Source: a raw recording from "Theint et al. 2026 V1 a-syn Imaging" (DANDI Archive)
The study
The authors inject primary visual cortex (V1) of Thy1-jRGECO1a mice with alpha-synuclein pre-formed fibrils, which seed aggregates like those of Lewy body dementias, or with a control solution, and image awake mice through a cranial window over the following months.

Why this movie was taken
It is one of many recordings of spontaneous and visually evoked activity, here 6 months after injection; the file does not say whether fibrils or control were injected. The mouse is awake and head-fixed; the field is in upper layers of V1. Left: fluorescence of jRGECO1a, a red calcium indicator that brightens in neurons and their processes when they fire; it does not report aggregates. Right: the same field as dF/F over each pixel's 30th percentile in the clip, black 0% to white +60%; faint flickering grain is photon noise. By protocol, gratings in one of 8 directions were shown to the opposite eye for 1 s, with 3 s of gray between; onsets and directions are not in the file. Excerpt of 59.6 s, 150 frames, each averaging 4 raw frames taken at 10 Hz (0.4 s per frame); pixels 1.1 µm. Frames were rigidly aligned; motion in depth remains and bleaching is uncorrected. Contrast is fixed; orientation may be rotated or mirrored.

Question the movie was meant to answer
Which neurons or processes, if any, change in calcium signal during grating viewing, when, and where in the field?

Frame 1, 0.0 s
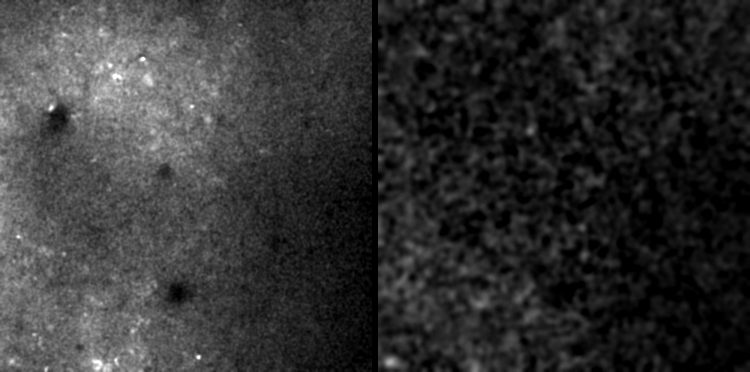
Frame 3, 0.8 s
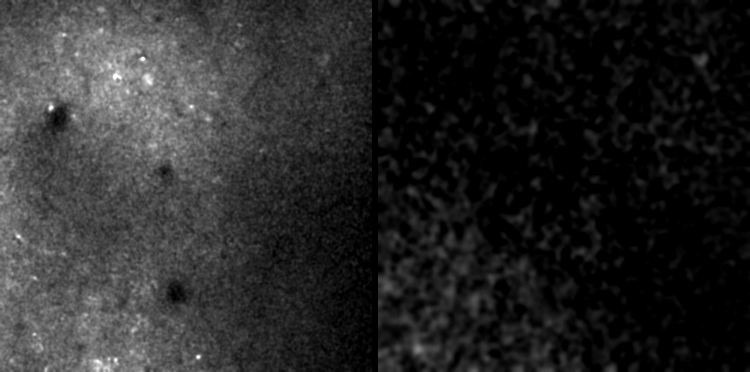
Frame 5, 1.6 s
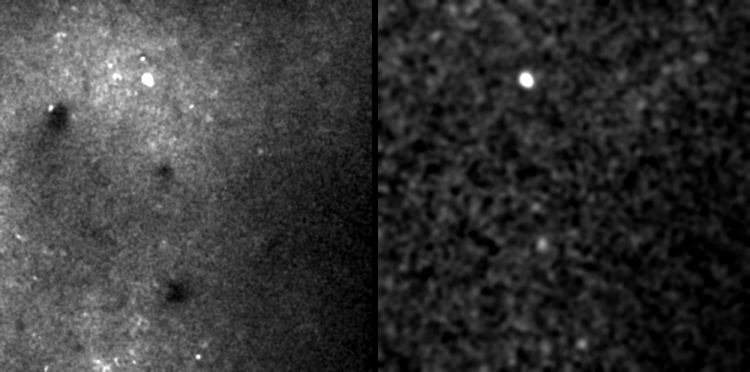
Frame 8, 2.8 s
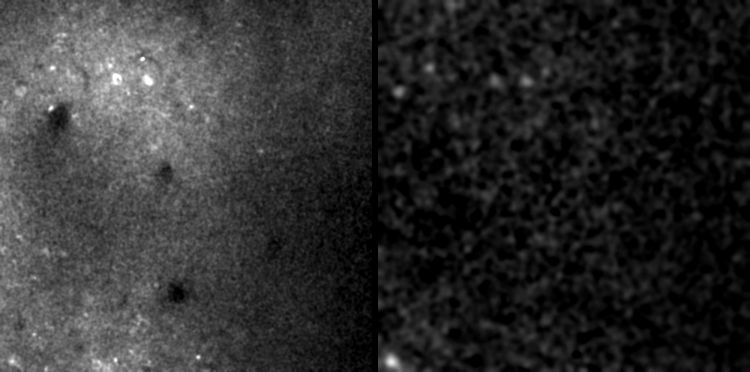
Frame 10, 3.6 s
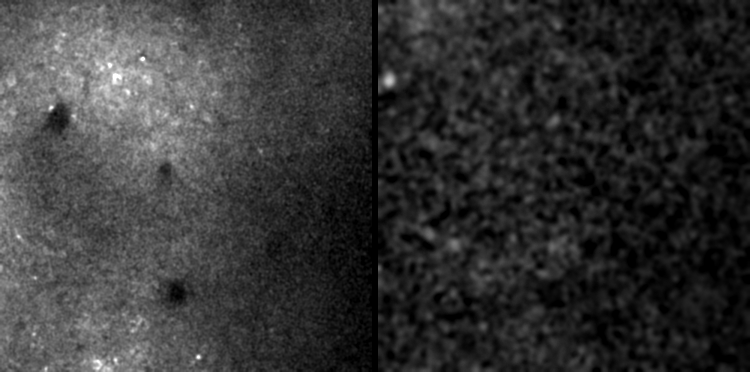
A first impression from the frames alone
One very active cell is locked to the 4 s cycle but opposite in phase to the neuropil. Seen: in the kymograph its bursts mostly fall in the dark intervals between field-wide neuropil stripes, and it is low or falling at most stripes (about 7, 27, 35.6, 39, 47 and 55 s). Known: some V1 neurons are suppressed by gratings or respond to stimulus offset. Inference: this cell may be driven by gray and suppressed by gratings, or may prefer another trial phase. The anti-phase also argues against neuropil bleed-through and shared depth motion. An isolated suppressed cell could be local competition, or altered inhibition if fibrils were injected.

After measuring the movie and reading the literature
A neuron probably silenced by each moving grating
One very active neuron in a mouse's visual cortex brightens in nearly every four-second stimulus cycle and goes quiet just as its neighbours respond, probably because the moving stripes suppress it, a known but uncommon kind of visual neuron; the stimulus times needed to prove this are missing.

The test that would settle this, aligning the cell to grating onsets by direction, cannot be run: neither onsets nor directions are in the file. What follows is one cell's timing relative to its neighbours; the cause is inferred.

Seen: the bright punctum is a soma-sized neuron, about 15 by 11 pixels. It follows the 4 s trial period: best period 3.98 s, power at 0.25 Hz 17 times the band mean, well beyond an autoregressive null. Neuropil is locked too. They are not opposite in phase: the neuron leads by 0.8 to 1.15 s, near a quarter cycle, with a weakly positive zero-lag correlation. At 12 neuropil peaks it is low at nine, average at one and high at two.

The order is consistent. The neuron climbs at 0.8 s of the cycle, is high until 2.4 s, and falls as neuropil rises to its 3.2 s peak. Other cells' events cluster at 3.2 to 3.6 s, 40 of 91. There the neuron is below its mean and its median in 15 of 15 cycles; never-clipped rim pixels give 14 of 15.

That count alone is weak, because sparse cells sit below their mean most of the time. Counting against each cell's own median, 2 of 26 cells here, 2 of 51 in mouse 284, none of 112 in the other two grating movies and none of 79 without gratings pass 14 of 15. Only two of the four are not sparse: this neuron and one in mouse 284. The claim is therefore about two cells in 189.

Could processing produce it? Averaging makes a cycle exactly ten frames, but spontaneous movies made the same way have no cell that passes the locking threshold. Residual motion, a simple light leak, subtraction and clipping do not set the phase. The excerpt is 60 s of 150 s, so stability beyond it is unknown; both halves agree.

The simplest reading, about 65%, is a suppressed-by-contrast neuron, active in gray and silenced by most gratings. It assumes the shared pulse is the grating response. If the pulse were an offset response, the neuron would be grating-driven. Slow resumption after the inferred grating, and jitter that does not favour the fall over the rise, count against simple release; offset or anticipatory firing remain. Fibril effects cannot be tested.

The class is established: an open mouse V1 study with 8-direction gratings reports 1-5% of neurons suppressed by all gratings, with VIP cells a major source. The source preprint could not be read. Nothing new remains beyond one unaligned example.

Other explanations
(1) Grating-driven, untuned cell, with the neuropil and other-cell pulse being a later offset or arousal response; about 18%. For: nothing fixes the onset; jRGECO1a decay could stretch a 1 s response. Against: 40 of 91 events of the other cells fall at the pulse, so most would have to be offset-driven.
(2) Offset/gray-driven or anticipatory cell in a fixed 4 s rhythm, not release from suppression; about 12%. For: it fires late in the inferred gray, just before the pulse. Against: slow for an OFF response; separating it needs irregular intervals.
(3) Motion, light leak, clipping or neuropil subtraction; under 3%. Against: checks.
(4) Intrinsic bursting that happens to match 4 s; about 2-3%. Against: period 3.98 s, locked for 15 cycles; no cell in the spontaneous movies passes the locking threshold.
(5) Fibril-altered inhibition as the cause of suppression: untestable, treatment is not given; not needed.

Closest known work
PMC7591255 (opened, passages): calcium imaging of mouse V1 with drifting gratings in 8 directions. States that a small, consistent 1-5% of neurons are suppressed by all, usually high-contrast, gratings ("suppressed-by-contrast"), that VIP neurons are a major source in V1, and plots the suppressed fraction per Cre line, including layer 2/3 pyramidal cells. Same: broadly untuned drop during gratings, activity in gray; our 2 clear cells of 189 in grating movies (about 1%) fit that rate, though our selection differs. Differs: known stimulus times, contrasts and cell types; GCaMP6f; no fibrils. What is left as new: only an unaligned example in a Thy1-jRGECO1a mouse of unknown treatment. It cites de Vries 2020; the id I tried for that paper, PMC6948932, did not open, nor did PMC3040721. PMC8643497 (opened, passages): fibril-seeded mice, but S1 imaging; no suppressed-cell passage found. PMC8114876 and PMC4460767 (opened, searched for "suppress", no match). PMC4537103 (not opened): rebound depolarization after brief oriented stimuli in mouse V1; a lead for rival 2.

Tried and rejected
Strict antiphase: rejected, a quarter-cycle lead fits. My earlier claim that mouse 284 (139,230) matches the target through 15/15 cycles below mean: withdrawn, it is sparse (skew 1.4) and below its own median in only 11/15. (108,182) in the main movie is 15/15 below median but sparse (skew 1.8, R=0.54), so may just be a cell active at another phase. Additive light leak: slope scales with brightness. Lateral motion: no correlation. Frame-to-template similarity correlates with the cell (r=0.52) but has almost no 4 s component; the bright cell probably raises it (inference). Subtraction artefact: phase unchanged. Clipping: phase survives in never-clipped pixels, count drops to 14/15. Grating onset from raw frame number and a constant trial clock: inconsistent, session phases 3.55, 1.92, 1.90. Tight fall with loose rise: not robust to window choice. The locking threshold is not perfectly clean: at periods of 3.3-5 s, 0-6 cells per movie also pass.

